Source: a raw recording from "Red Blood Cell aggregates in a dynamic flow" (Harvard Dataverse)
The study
Human red blood cells in their own plasma are sheared in a microchannel by a co-flowing second fluid, and aggregates are detected automatically by size. The collection covers two samples (#6 at 23 °C, #11 at 37 °C, so sample and temperature are confounded), three hematocrits and five flow rates, one recording each.

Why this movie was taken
It is the sample #6, 15% hematocrit, 35 µL/hr condition (23 °C, listed shear rate 27.7/s). Transmitted light, 20X, about 0.54 µm/pixel (inferred). Single view cropped to the blood layer, entraining fluid above and wall below; flow right to left (all inferred). Only the authors' processed video exists: a detection tint over the grey image, not a stain. Blue is small, green medium, red large (order inferred, limits unknown); small black circles appear to mark centroids. Touching or overlapping cells can be tinted as one object, so colour changes need not mean binding or break-up. 60 frames, 0 to 7.4 s, 0.125 s apart, subsampled from 160 frames/s; cells move more than a diameter between frames, so may not be trackable. Motionless specks are probably dirt. Time since flow onset is unknown; no stimulus is recorded.

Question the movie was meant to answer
What sizes of aggregate are detected in the flowing blood layer under this condition, and do they vary over the recording?

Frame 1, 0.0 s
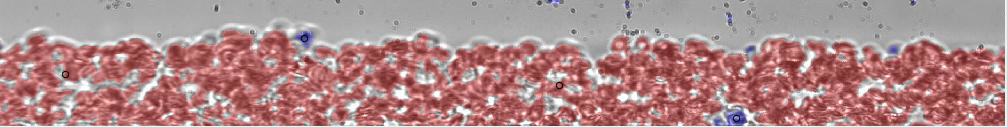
Human red blood cells are travelling in their own plasma as a layer about 45 µm thick in this view, between the channel wall and a faster co-flowing fluid that drags the layer along and shears it. Red cells are deformable discs about 8 µm across. In other work, fibrinogen and other large plasma proteins draw them face to face into rouleaux, by bridging or depletion [PMC5554189]; this attraction is weak and reversible, so shear both brings cells into contact and pulls stacks apart. That balance makes blood thicker at low shear. The recording asks which cluster sizes persist at 15% hematocrit and a listed 28/s. In a similar two-fluid channel, aggregates grew mainly below about 10/s, most clearly at 10% hematocrit [PMC6053157], so partial dispersal is expected here.

At this moment the cells are crowded: rounded outlines overlap through most of the layer, with plasma showing only as small, irregular gaps. The detector joins nearly all of them into what appear to be two large objects, divided by a narrow plasma cleft, and counts only a few small ones at the layer's edge and near the wall. Because cells at different depths overlap in transmitted light, this need not mean two giant bound aggregates. The scalloped upper boundary follows individual cells or small groups, and no red cells are visible in the entraining fluid, so they remain confined to their plasma stream.

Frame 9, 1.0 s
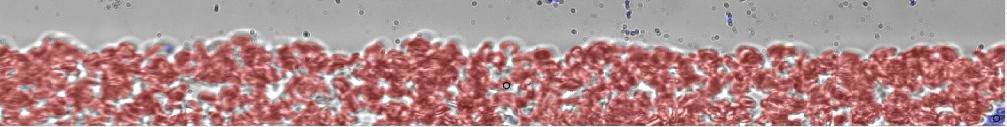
The red cell layer is being replaced by flow while its crowded organisation persists. If shear is roughly uniform at 28/s across some 40 µm, cells at the upper edge would move about 1 mm/s and cross the view in about half a second, so most cells here are probably new arrivals. The plasma gaps and edge bumps have a new arrangement in every frame, yet packing hardly changes and the layer thins by only about 2 µm.

The detector's count moves from two large objects to one, back to two at 0.9 s and to one again. That follows whether a plasma cleft happens to cross the layer, so it is not evidence of aggregates fusing or breaking. Small objects appear briefly at the edge, where a few cells stand clear of the crowd. Toward the wall, many cells look narrower and streaked along the flow, perhaps discs or short stacks seen edge-on. The specks over the entraining fluid never move, so they are probably dirt and say nothing about its speed.

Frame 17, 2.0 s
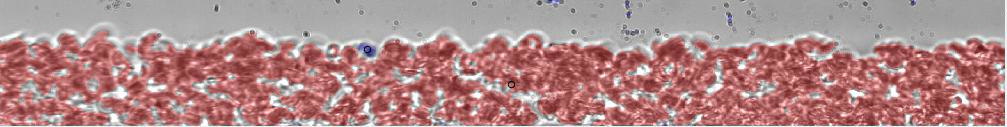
The red cell layer stays in a sheared flow, and its upper edge can now be timed roughly. A raised cell or small group, with a notch just upstream, seems to reappear about 110 µm farther along at 1.5 s and again at 1.6 s, or about 0.9 mm/s. The match is uncertain, because the surface outline compared as a whole over the first two seconds fits steps nearer 140 µm, about 1.1 mm/s. Plasma gaps deep in the layer also travel, at about 0.5 mm/s near the lower limit of the view. Fluid there is therefore not at rest, and the wall probably lies beyond the view. Across the visible layer this gives only about 15/s, less than the listed 27.7/s, although overlap of cells at different depths blurs the comparison. An edge group apparently lasting 0.25 s shows only that neighbours there separate slowly, not that they adhere.

The detector reports one large object throughout. Even the deep plasma cleft at 1.4 s leaves cells overlapping beneath it, so the layer still counts as one. Only a few cells near the edge or wall register as small, in no consistent trend, so these frames show neither growing aggregation nor dispersal.

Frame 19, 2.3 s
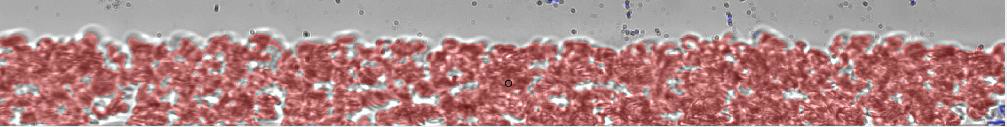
The red cell layer keeps its crowded, sheared organisation, with no sign that cells are binding into larger clusters or dispersing. Its thickness is about 45 µm, some 2 µm more than at 1.5 s, and its plasma gaps form new patterns in each frame because flow carries in different cells. The detector still joins nearly the whole layer into one object, which reflects overlap rather than adhesion.

At the upper edge, one cell or small group counts as separate at 2.0 s, and another stands clear in a plasma notch at 2.1 s. The second lies about 110 µm upstream of the first. Surface outlines and deeper plasma gaps have both, on average, shifted right to left, so the two are different cells and not one moving against the flow. Neither has a clear separate match in the next frame, so each probably came to overlap its neighbours again. The small objects now at the wall and field margin may be only parts of cells cut off by the field, so they do not show break-up.

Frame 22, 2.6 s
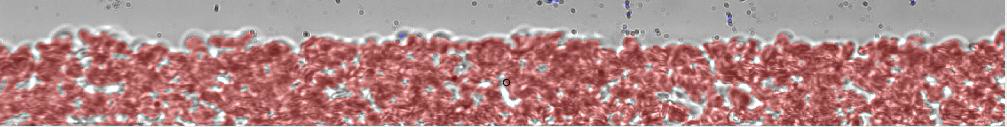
The upper edge of the red cell layer now gives better evidence of flow direction. Two raised cells or small groups at 2.3 s seem to reappear, similarly spaced, about 130 to 140 µm downstream at 2.4 s. A plasma notch followed by a flatter stretch of cells then probably makes two similar steps by 2.6 s. These matches support right-to-left flow at about 1.1 mm/s, though cell identities remain uncertain. Since plasma gaps near the lower limit of the view also move, at about 0.5 mm/s, the visible layer is sheared at only about 15/s on average.

Edge neighbours travelling together for 0.1 to 0.25 s may simply share the same flow speed, without adhering. Deeper in the layer, plasma gaps differ in every frame and occupy slightly less of it than in the first second. The layer has also thickened gradually, from about 43 µm at 1.5 s to 46 µm. The detector still joins nearly everything into one object, which grows with the layer. The small objects at the downstream margin are probably pieces cut off by the field, so no aggregate growth or break-up is shown.

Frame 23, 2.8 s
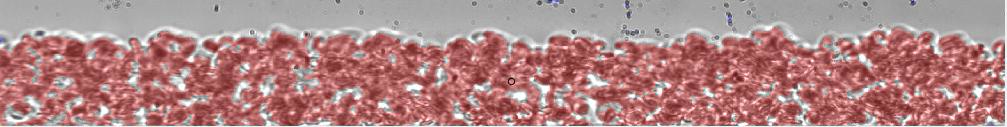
The red cell layer keeps shearing past without visible clustering or dispersal, and its upper edge adds tentative support for right-to-left flow. A raised group of surface cells midway along the view at 2.6 s and another at the upstream margin seem to reappear about 120 to 130 µm downstream. That is roughly 1 mm/s, in line with the last estimate, although similar rounded cells could be mismatched.

The detector's single large object behaves differently from these cells: its centroid shifts only about 3 µm. It therefore describes the outline of a crowded layer through which cells pass, not a bound aggregate carried by the plasma. A small fragment tinted as separate at the edge at 2.6 s carries no centroid mark, probably because it is smaller than one cell, and has no clear counterpart now.

Deeper in, plasma gaps again form a new pattern, one curving around a rounded cell outline. Local crowding probably varies as cells are carried past at depth-dependent speeds, but none can be followed here. The layer continues to thicken slightly, to about 47 µm.

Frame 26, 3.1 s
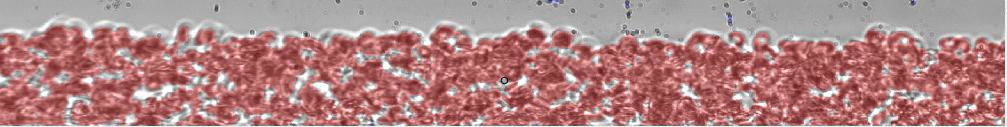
The upper edge of the red cell layer can now be followed through three successive steps, giving the strongest evidence yet that flow runs right to left. A raised group of cells advances about 125 to 130 µm per frame from 2.8 to 3.1 s, and a second group farther upstream makes matching steps from 2.9 s. That is about 1.0 mm/s. Cells near the lower limit of the view also travel, though at less than half that speed, so shear within the layer is well below the 26/s that a motionless lower edge would imply.

A cell, or a few overlapping cells, rides in the plasma notch some 30 µm behind the first group. Part of it is tinted as separate at 2.9 s, and a larger part is counted at 3.0 s, but no separate object remains there at 3.1 s. The neighbours keep nearly the same spacing meanwhile, so this probably reflects changing overlap, not detachment and rebinding. Similar edge speeds could preserve that spacing without adhesion. Deeper plasma gaps keep changing. The layer is slowly thickening, reaching nearly 49 µm, with plasma gaps taking up less of it than in the first two seconds; more cells or more overlap could explain that without aggregation.

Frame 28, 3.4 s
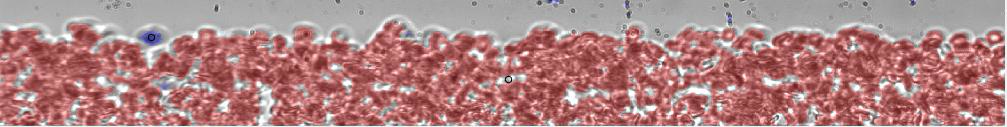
Shear at the upper edge of the red cell layer is now probably drawing neighbouring cells apart. A raised pair of cells advances about 125 to 130 µm per frame, repeating the right-to-left speed of roughly 1 mm/s. A darker cell, or small overlapping group, lying a few micrometres deeper seems to take shorter steps of about 110 µm. It falls behind the raised cells next to it, the spacing growing from about 13 to 36 µm. The match is tentative, and the lag is larger than shear in the plane of view readily explains: plasma gaps and cells in the upper third of the layer move at nearly the same speed, so 3 to 4 µm of depth should cost only a few micrometres per step. This cell may instead lie nearer the channel floor or ceiling, where flow is slower.

By 3.4 s plasma surrounds this cell and the detector counts it as small. That is a plausible separation of neighbours, but whether they had ever adhered is unknown. Deeper, plasma arches over a patch about 20 µm wide, perhaps several clustered cells, but with no earlier counterpart it cannot be called a bound aggregate. The layer has thickened a little more, to about 50 µm.

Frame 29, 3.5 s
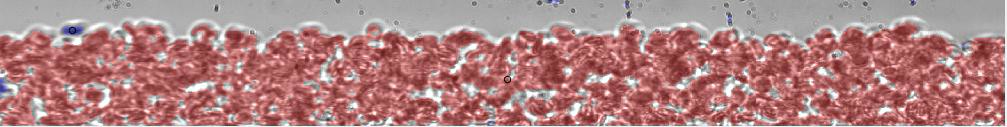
The red cell layer keeps shearing from right to left, and the cell that seemed to be separating at 3.4 s has probably left the view. At about 1 mm/s it would have passed the downstream margin, so whether it stayed apart cannot be known. The small object now at the upper edge lies only about 42 µm downstream of that cell's position, too short a step for the same cell. It better fits a rounded cell or small group that was counted with the layer about 123 µm upstream. Plasma now partly outlines it, which could reflect shear opening a gap or only less overlap.

Deeper down, the arched plasma gap and its possible cluster have no convincing counterpart. Cells at that depth should move more slowly and so remain in view, so local neighbours probably rearranged or overlapped differently within 0.125 s. That weakens the case for a lasting aggregate without excluding one. Thickness and crowding are unchanged.

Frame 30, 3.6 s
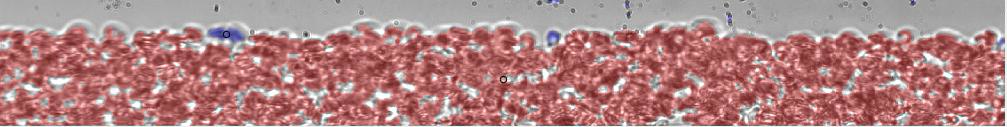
The red cell layer keeps shearing past, and its upper edge again sheds outlines that look separate. The object newly counted as small near the downstream end is long and low, about 19 by 7 µm, so it is probably two or more neighbouring cells. A similar flattened profile was counted with the layer about 127 µm upstream at 3.5 s, matching the usual step. If it is the same group, its cells stayed together while plasma opened beneath them, through shear or reduced overlap; shared speed could do this without adhesion.

A second small object, about 6 by 7 µm, is compact enough to be a single cell and has plasma on most of its outline. It is tinted as separate but carries no centroid mark, so it probably falls below the detector's size limit, and its earlier position is uncertain. The small object near the downstream margin at 3.5 s has probably left the view. Deeper plasma gaps form a new pattern, and the layer remains near 50 µm thick, so two separate edge outlines do not establish dispersal.

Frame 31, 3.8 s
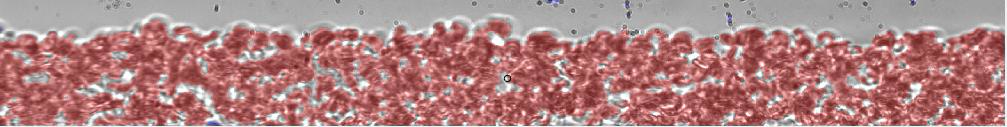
The red cell layer keeps moving downstream while the cells that stood apart at its edge lose their separate outlines. The flattened group has probably left the view: another step of about 125 µm would carry it just past the downstream margin. The compact object should now lie about halfway along the downstream half of the edge, where rounded outlines are counted with the layer. If it is among them, it probably came to overlap its neighbours again, which need not mean binding. Two raised groups seem to advance about 110 to 125 µm, consistent with the usual edge speed.

Deeper, plasma forms a crooked channel through roughly 17 µm of depth, its upper part leaning downstream, as shear would tilt it. The differing speeds of plasma gaps within the layer imply about 15 to 20/s, which would displace its ends by some 30 to 45 µm before the next frame, so such cell arrangements should be short-lived. The only clear small object in the layer is a fragment at the wall, probably cut off by the field. The layer is now about 51 µm thick, 7 to 8 µm more than near 1.0 s, with no sign that larger clusters caused it.

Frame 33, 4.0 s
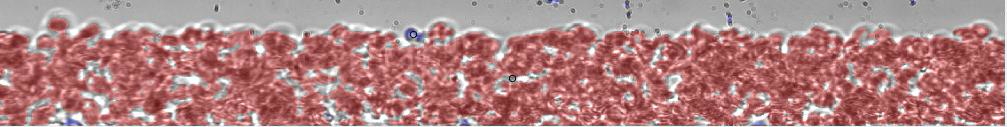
The red cell layer keeps shearing toward the downstream margin, carrying a raised cell or small overlapping group that stays at its surface. This group seems to advance about 113 and then 123 µm, close to the usual edge speed. Its outline looks rounder and stands prouder by 4.0 s, perhaps because shear is rotating it, but it remains joined to the layer in the detector's count.

A small, probably single, cell is tinted as separate at the edge at 3.9 s, and another, now counted, lies within about 5 µm of that place. At this flow speed they should be different cells, so the repeat does not show one cell staying free. Mid-layer, a small outline bordered by plasma at 3.9 s has no separate counterpart now, fitting transient gaps among crowded cells rather than dispersal.

The layer has reached about 51 µm, after a gradual rise from about 43 µm between 1.5 and 4.0 s, and plasma gaps take up less of it than at the start. A shift of the boundary with the entraining fluid, or a richer supply of cells, could do this; neither requires aggregation. The detector's single large object has grown with the layer for the same reason.

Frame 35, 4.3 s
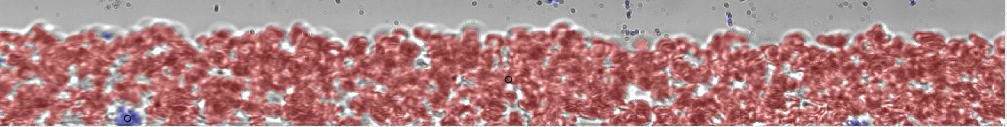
A slightly thinner stretch of the red cell layer is now being carried in from upstream. At 4.1 s the cells' upper edge near the upstream margin drops by about half to one cell diameter. By 4.3 s the lowered edge extends well into the view, and its leading end has moved roughly 130 to 140 µm, close to the usual edge step. The thinning therefore probably travels with the cells, through a local shortage of surface cells or a small shift in the fluid boundary, rather than reflecting dispersal. It interrupts the gradual thickening of the previous seconds. The cells beneath stay crowded, and the detector still joins them into one large object.

The two edge fragments tinted as small at 4.1 and 4.3 s are probably not the same cell, as that would need about 155 µm in one step. Small objects near the wall lie about 74 µm apart across the same frames. Plasma gaps and cells at the lower limit of the view typically travel about 45 to 65 µm per frame, so these could be one cell, a little faster than its surroundings, or two. Either way, the fluid seen there is moving and the wall itself probably lies beyond the view.

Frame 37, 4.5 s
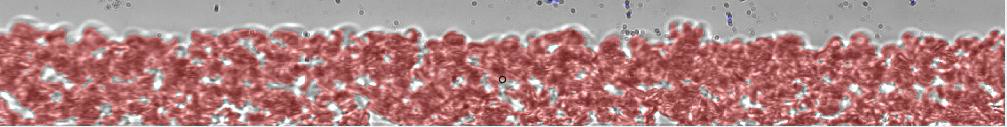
The thinner stretch of the red cell layer keeps moving downstream, but cells still stand proud along it, so its edge is uneven rather than evenly lowered. The layer as a whole is now about 49 µm thick, down from 51 µm at 4.0 s. The clearest raised cells are a compact group of several rounded cells, which seems to advance about 139 µm from 4.4 to 4.5 s, the usual surface step. A lower raised group just downstream advances about 122 µm; lying a little deeper it may move more slowly, although matching errors could account for much of the difference. The taller group's outline becomes more lobed, probably through rotation or altered overlap; riding together for one frame does not show that its cells adhere.

The edge fragment tinted as small at 4.4 s has probably almost left the view or rejoined its neighbours' outline. With the wall objects also uncounted, the detector now finds one large object. Near the downstream wall, an 18 µm plasma slit leans downstream toward the surface, as shear would tilt it. Deeper crowding shows no clear change.

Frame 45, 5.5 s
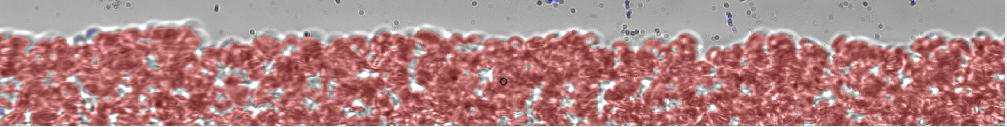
At the surface of the red cell layer, one cell, or possibly a small stack, stands almost clear of its neighbours, the best case so far of an outline staying separate between frames. From 5.0 to 5.1 s a tilted object about 9 by 5 µm seems to advance 140 µm and lie about 2 µm farther out, keeping its upper end downstream as shear would lean it. A plasma cleft and raised cell behind it make similar steps, so it is probably carried at the common edge speed, about 1.1 mm/s. At 4.9 s a dark rounded cell, already partly outlined by plasma but joined to the layer, lies just where this object should have been. If it is the same cell, plasma opened around it over two frames; partial detachment is plausible, but reduced overlap would look alike, and prior adhesion is unknown.

By 5.5 s a raised mass of many cells, ending in an abrupt drop, has moved about 130 µm, so surface thickness varies locally. The layer nevertheless averages about 48 µm, some 3 µm below its 4.0 s peak, so the thinning has lasted. Several deep plasma gaps also lean downstream toward the surface. A wall object counted at 5.0 s is not counted at 5.1 s, and one large object dominates throughout, giving no evidence of growing aggregation or dispersal.

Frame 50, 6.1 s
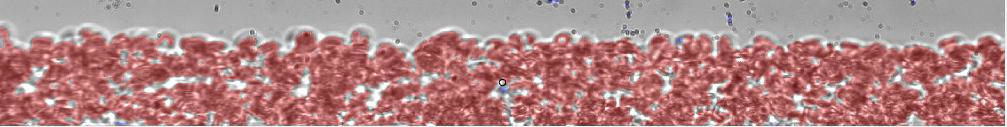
The red cell layer goes on shearing downstream with local unevenness at its surface, and it has thinned slightly further, to about 46 to 47 µm. The raised mass has left the view. Between 5.8 and 5.9 s a surface notch and the raised cells behind it seem to advance about 137 µm, and another pair advances about 140 µm from 6.0 to 6.1 s, close to the earlier 1.1 mm/s.

In the first notch, a blurred outline about 10 µm across, probably one cell or a small overlapping group, counts as separate at 5.9 s with plasma beneath it. Cells there were joined to the layer one frame earlier, and by 6.0 s no separate object remains downstream. Farther upstream, a small, probably single, cell counted at 5.8 s seems to stay outlined at 5.9 s, moving in step with its raised neighbours. Shear may briefly have opened these gaps, but changing overlap explains them equally well.

Small objects by the wall at 5.6, 5.8 and 5.9 s lie about 103 and 121 µm apart. Cells at the lower limit of the view do move, but typically only 45 to 65 µm per frame, so these are probably different cells. Deep plasma gaps keep changing in arrangement.

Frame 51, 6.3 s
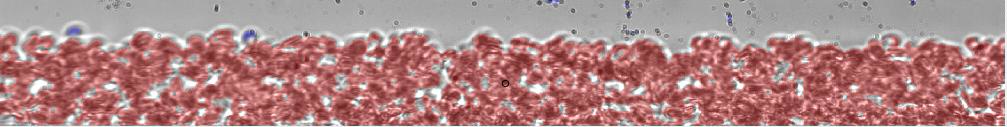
The red cell layer keeps shearing past without lasting change, while two cells or small groups now stand clear enough at its downstream surface to be tinted as separate. One is about 9 by 5 µm and sits slightly proud of its neighbours, and the other is of similar size; neither carries a centroid mark, so both probably fall below the detector's size limit of roughly one cell. Steps of roughly 123 and 142 µm could link them to raised cells joined to the layer at 6.1 s. Shear may have opened plasma beneath them, but reduced overlap would look the same.

A small outline tinted in a surface notch at 6.1 s meanwhile loses its separate tint. The notch and its flanking raised cells probably advance 120 to 130 µm, so neighbouring cells may now overlap it.

Deeper, two plasma gaps lean upstream toward the surface, opposite to the tilt shear should produce. Gap tilt, used earlier to support shear, is therefore weak evidence; rearrangement among crowded cells probably also shapes gaps. Nearly all cells remain one detected object, without a clustering trend.

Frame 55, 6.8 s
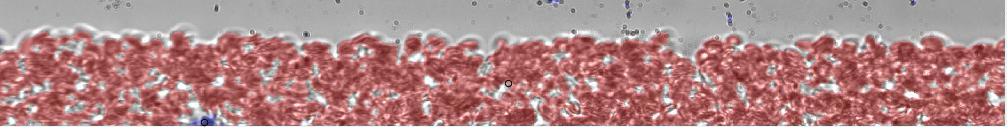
The red cell layer keeps shearing downstream with its crowding and thickness unchanged, but one cell at its surface probably stays apart from its neighbours for two frames. An outline about 7 to 9 µm across, too small to receive a centroid mark, is tinted as separate at 6.4 and 6.5 s, advancing some 116 µm, or about 0.9 mm/s. That is slower than the usual surface step, so the match is tentative. By 6.6 s nothing separate remains where it should be, so renewed overlap is likelier than lasting detachment. Farther upstream, a raised mass and the drop behind it advance about 120 µm from 6.6 to 6.8 s, at much the same speed.

Deeper, plasma curves over a rounded, cell-sized outline at 6.4 s, and a branched gap at 6.5 s holds a thin dark profile about 9 µm long, perhaps a disc seen edge-on. Neither arrangement can be followed, as expected if shear carries and reshuffles cells quickly.

The small object by the wall at 6.8 s has no clear earlier counterpart and is probably cut off by the field; its count shows no dispersal.

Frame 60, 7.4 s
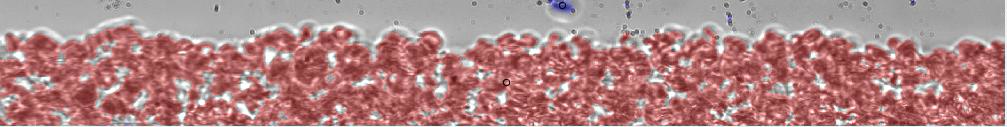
A single small body, new in this view, now travels through the entraining fluid above the red cell layer and moves plainly right to left, like the cells. It enters at the upstream margin at 7.1 s and makes even steps of about 82 and 86 µm by 7.4 s, nearly 0.7 mm/s. It could be a stray red cell, a small clump or debris, so it does not show that cells are leaving the layer.

The surface cells still seem to advance 110 to 140 µm per step, faster than this body. It looks out of focus, so it probably rides near the channel floor or ceiling, where fluid is slower. Depth therefore matters: speeds read through the whole depth of the layer blend faster and slower cells.

The layer stays crowded, with a locally uneven surface. It ends about 47 to 48 µm thick, some 3 µm thicker than at the start, with plasma gaps occupying a smaller share of it. Brief small counts show no trend. The recording therefore ends with a changed layer but without visible net aggregation or dispersal, although overlap hides the true cluster sizes.

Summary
Human red blood cells travel in plasma as a crowded layer, sheared by the faster fluid beside it. In other work, plasma proteins such as fibrinogen draw red cells into weak, reversible stacks [PMC5554189], which shear both assembles and breaks. Here flow replaced the cells continually. Surface outlines advanced right to left by about 140 µm per frame, 1.1 mm/s, on average; a body in the entraining fluid at 7.1 to 7.4 s moved the same way. The upper third of the layer moved almost together, while cells at the lower limit of the view still travelled at about 0.35 to 0.5 mm/s. Shear was therefore uneven: about 15/s across the visible layer and 20/s in its lower half, below the listed 27.7/s, though overlapping depths blur this.

The layer was not steady. It thickened from about 43 µm at 1.0 to 1.5 s to 51 µm at 4.0 s, then settled near 47 µm, while plasma gaps deep in it shrank from about 15% to 11% of the area. Single cells or small groups briefly stood clear, notably at 3.4, 3.6, 5.0 to 5.1 and 6.4 to 6.5 s. Shear may have parted some neighbours, but changing overlap explains most cases equally well.

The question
The movie answers partly. Detected sizes are lopsided: one large object spans nearly the whole layer, with no medium class. The large count was two at 0.0 and 0.9 s and one in every other frame. Its tinted area did vary, from about 19,000 µm² near 1.4 s to 24,000 µm² near 3.5 to 4.0 s and 22,500 µm² at the end, following layer thickness and gap closure rather than demonstrated aggregation. One or two small objects were counted in the layer in 24 of 60 frames, without a clear trend; smaller tinted fragments, below about one cell, carry no centroid mark.

True aggregate sizes remain unanswered. The large object's centroid barely moves while cells stream through it, so it outlines overlapping cells rather than one bound aggregate. A similar study also found separate aggregates hard to distinguish at 15% hematocrit [PMC6053157].

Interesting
1. Surface neighbours kept nearly constant spacing at 2.8 to 3.1 s. This could mean weak adhesion or merely equal speed, since the upper layer moves almost as one. The spacing is moderately certain, adhesion is not. Compare plasma with a non-aggregating buffer, or add dextran, in a thin channel at the original 160 frames/s.

2. The layer thickened by about 8 µm and then partly thinned again within seconds. This could reflect uneven cell supply or a drifting fluid boundary, perhaps from the pumps; the slower recording at the same hematocrit (10 µL/hr) also thickens. I am sure of the change, not its cause. Track the boundary with a plasma dye while logging pump pressure.

3. The upper layer is nearly unsheared while the lower half is sheared. A crowded core moving together could do this, but so could blending of cells at different depths; the out-of-focus body, at only 0.7 mm/s, suggests speed varies with depth. The profile is fairly secure, its cause a guess. Map velocity by depth with tracer beads or confocal micro-PIV.

